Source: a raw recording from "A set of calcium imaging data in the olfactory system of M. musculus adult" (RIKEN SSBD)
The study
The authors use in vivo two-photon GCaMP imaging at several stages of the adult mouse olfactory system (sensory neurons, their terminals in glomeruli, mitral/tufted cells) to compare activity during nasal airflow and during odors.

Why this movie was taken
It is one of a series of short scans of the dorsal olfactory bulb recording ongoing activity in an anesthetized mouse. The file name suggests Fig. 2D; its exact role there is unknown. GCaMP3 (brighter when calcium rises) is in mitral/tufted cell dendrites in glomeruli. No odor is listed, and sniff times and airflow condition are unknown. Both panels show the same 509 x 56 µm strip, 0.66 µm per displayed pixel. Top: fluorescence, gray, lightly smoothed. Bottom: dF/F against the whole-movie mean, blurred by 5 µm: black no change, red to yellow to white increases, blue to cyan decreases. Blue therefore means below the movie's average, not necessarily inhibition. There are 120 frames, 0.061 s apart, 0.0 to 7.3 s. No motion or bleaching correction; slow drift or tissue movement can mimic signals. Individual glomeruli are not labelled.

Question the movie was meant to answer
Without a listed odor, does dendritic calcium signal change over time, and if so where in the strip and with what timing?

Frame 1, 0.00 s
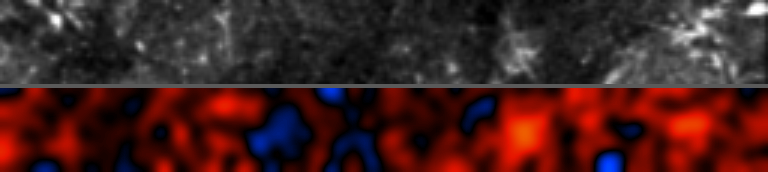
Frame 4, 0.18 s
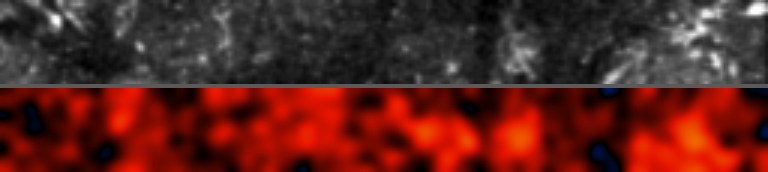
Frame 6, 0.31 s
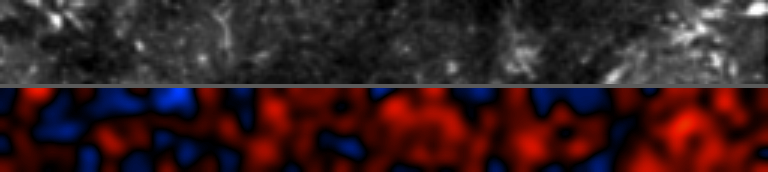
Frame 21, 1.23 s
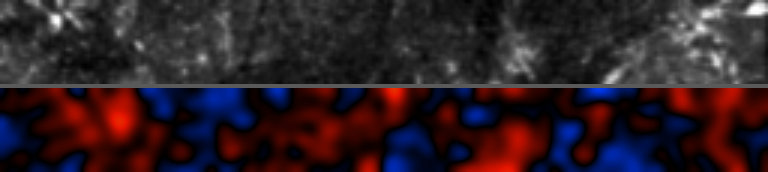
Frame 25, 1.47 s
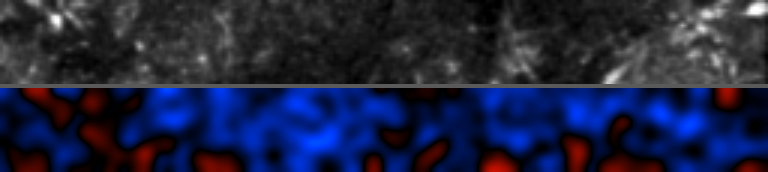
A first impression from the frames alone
A persistent 2.8 Hz beat concentrated in one glomerulus-sized territory without a listed odor. Frames: this territory brightens and dims about every 0.36 s through the whole scan (20 peaks in the notes), with repeated borders near the branched strand, while tissue toward the tuft beats much less. Known: anesthetized rodents breathe at 2–4 Hz, and airflow can drive sensory neurons mechanically. Inference: one glomerulus may be much more airflow-sensitive than its neighbors. The sharp lateral confinement argues against strip-wide motion, but not against a local change in depth.

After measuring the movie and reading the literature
Breathing-rate calcium beat in some olfactory glomeruli
In an anesthetized mouse with no listed odor, a patch of olfactory bulb dendrites about the size of one glomerulus brightens about 2.8 times a second, probably with breathing; the rhythm is weaker but present in over half of the strip, also appears in all three other movies opened, and is of a well-known kind.

What could not be tested comes first: there is no breathing trace, nasal block, calcium-insensitive channel or depth stack. The cause of the rhythm is therefore inferred; only the rhythm and its pattern are seen.

Each breath moves air over olfactory sensory neurons, and the bulb's output neurons can pulse with it even without an odor. The first reader saw such a pulse in one patch. The patch is real. From 162 to 257 µm along the strip, dim dendritic neuropil beats at 2.79 Hz with a 10% amplitude, keeps its phase over 20 cycles (R = 0.94), and exceeds equally dim tissue beside it in 19 of 20 cycles. Its width is roughly that of one glomerulus (median 77.5 µm), though no anatomical border is labelled.

The claim of one place must be narrowed. A second territory at 71-91 µm beats at 9%, and a weaker beat is detectable in 10 of 16 blocks of the strip, although only 4 of 16 exceed 5%. The phase-locked contrast with the neighbour is five-fold, but only 2.8-fold for single-cycle amplitudes. The second territory leads the first by 48 ms, or 54 ms in matched rows, in 19-20 of 20 cycles. One common movement would not easily do that.

Motion evidence is mixed but mostly unfavourable to an artefact. Sideways motion is about 0.06 µm; registration leaves the beat unchanged, and an imposed shift over ten times larger yields under 1%. Against my reading, regressing out the measured shift lowers the beat from 10.1% to 7.9%, bright structures change contrast by 1-2%, and a focus measure exceeds noise in two of five areas, including the territory itself. Depth movement may contribute.

Lower rows, scanned later, show a later stage of the cycle in 8 of 8 territories across four movies (26-60 ms), as expected of a continuous tissue signal sampled by a raster, though three values are lower than a full frame would give. All three other movies beat at 2.90-2.91 Hz, in fields that do not match this one, with strong and weak or silent places. They may come from one mouse.

I judge breathing-locked mitral/tufted calcium most likely (about 88%). Mechanical airflow, inhaled traces of odor and central rhythm cannot be separated here.

This is known biology. The nearest paper opened reports sniff-locking without odor in 90-100% of sensory-axon glomeruli and two thirds of tufted cells under anesthesia (PMC7378796). Another summarizes airflow responses that differ between glomeruli and reach mitral dendrites in about 80% of them, citing the probable source (PMC13116878). The source itself was not read. Little is left as new.

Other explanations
1. Local axial movement with breathing.
For: lateral motion at the same frequency, 1-2% structural contrast change, focus measure above noise in 2 of 5 areas tested.
Against: 10% in smooth dim tissue and 2% in equally dim neighbouring tissue; 48-54 ms timing difference between territories; beat amplitudes in the two barely correlated over cycles (0.19); adjacent strand shows no focus change. Depth itself unmeasured. About 8%.

2. Laser, detector or display artefact.
Against: not strip-wide, placed differently in 4 of 4 movies, present in the gray panel. Under 1%.

3. Blood volume or absorption.
Against (inference): should follow vessels and be much smaller. About 2%.

4. Ambient odor carried in with each breath.
Not separable here; about 30% as main drive.

5. Rhythm generated in the bulb or centrally.
Not excluded; about 10% as main drive.

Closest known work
Nearest opened: PMC7378796. Two-photon GCaMP6f without odor: under anesthesia 90.2% of sensory-axon glomeruli (100% phase-aligned), 67.5% of tufted cells and 17.8% of mitral cells lock to sniffs. Same: anesthetized mice, breathing-rate calcium rhythm. Differs: axon terminals and cell bodies, breathing recorded; not mitral/tufted dendrites in glomeruli.

PMC13116878 (opened): glomerulus-specific basal activity map, reduced by nostril plugging; summarizes airflow responses that differ between glomeruli and are present in dendrites. Differs: slow FRET sensor, basal levels.

PMC6597857 (passages): artificial inhalation of clean air excited 9.5% of superficial tufted cells and no mitral cells. Differs: cell bodies, 0.25 Hz, much sparser.

PMC8007577 (passages): attributes respiration-locked bulb activity mainly to sensory-neuron mechanosensitivity. Differs: field potentials.

PMC12686850 (passages): median effective glomerulus diameter 77.5 µm.

Iwata 2017: not opened.

Left as new: nothing of substance; only the numbers for these particular territories.

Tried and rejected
- Lateral motion as the cause: synthetic positive control passed, registration made no difference, regression left 7.9 of 10.1%.
- Chance periodicity: permutation and off-frequency nulls.
- Low brightness inflating dF/F: the equally dim neighbour beats much less, and absolute amplitude is also higher in the territory (0.0082 against 0.0019).
- Confinement to one territory: rejected.
- Defocus test: mixed, above noise in 2 of 5 areas; not a clean exclusion.
- Same field in the other movies: no match found.
- Averaging, projection or excerpting: the territory is measured in the gray panel, independently of the dF/F baseline and colouring; display smoothing is described as spatial and cannot make a rhythm; all 120 frames were used. Column averaging mixes rows up to about 60 ms apart, so phases were rechecked in matched rows. Sampling is 16.3 Hz, so a rhythm above 8.2 Hz could in principle alias, but the smooth row-to-row phase shift fits 2.8 Hz.
- Source paper: not reachable.

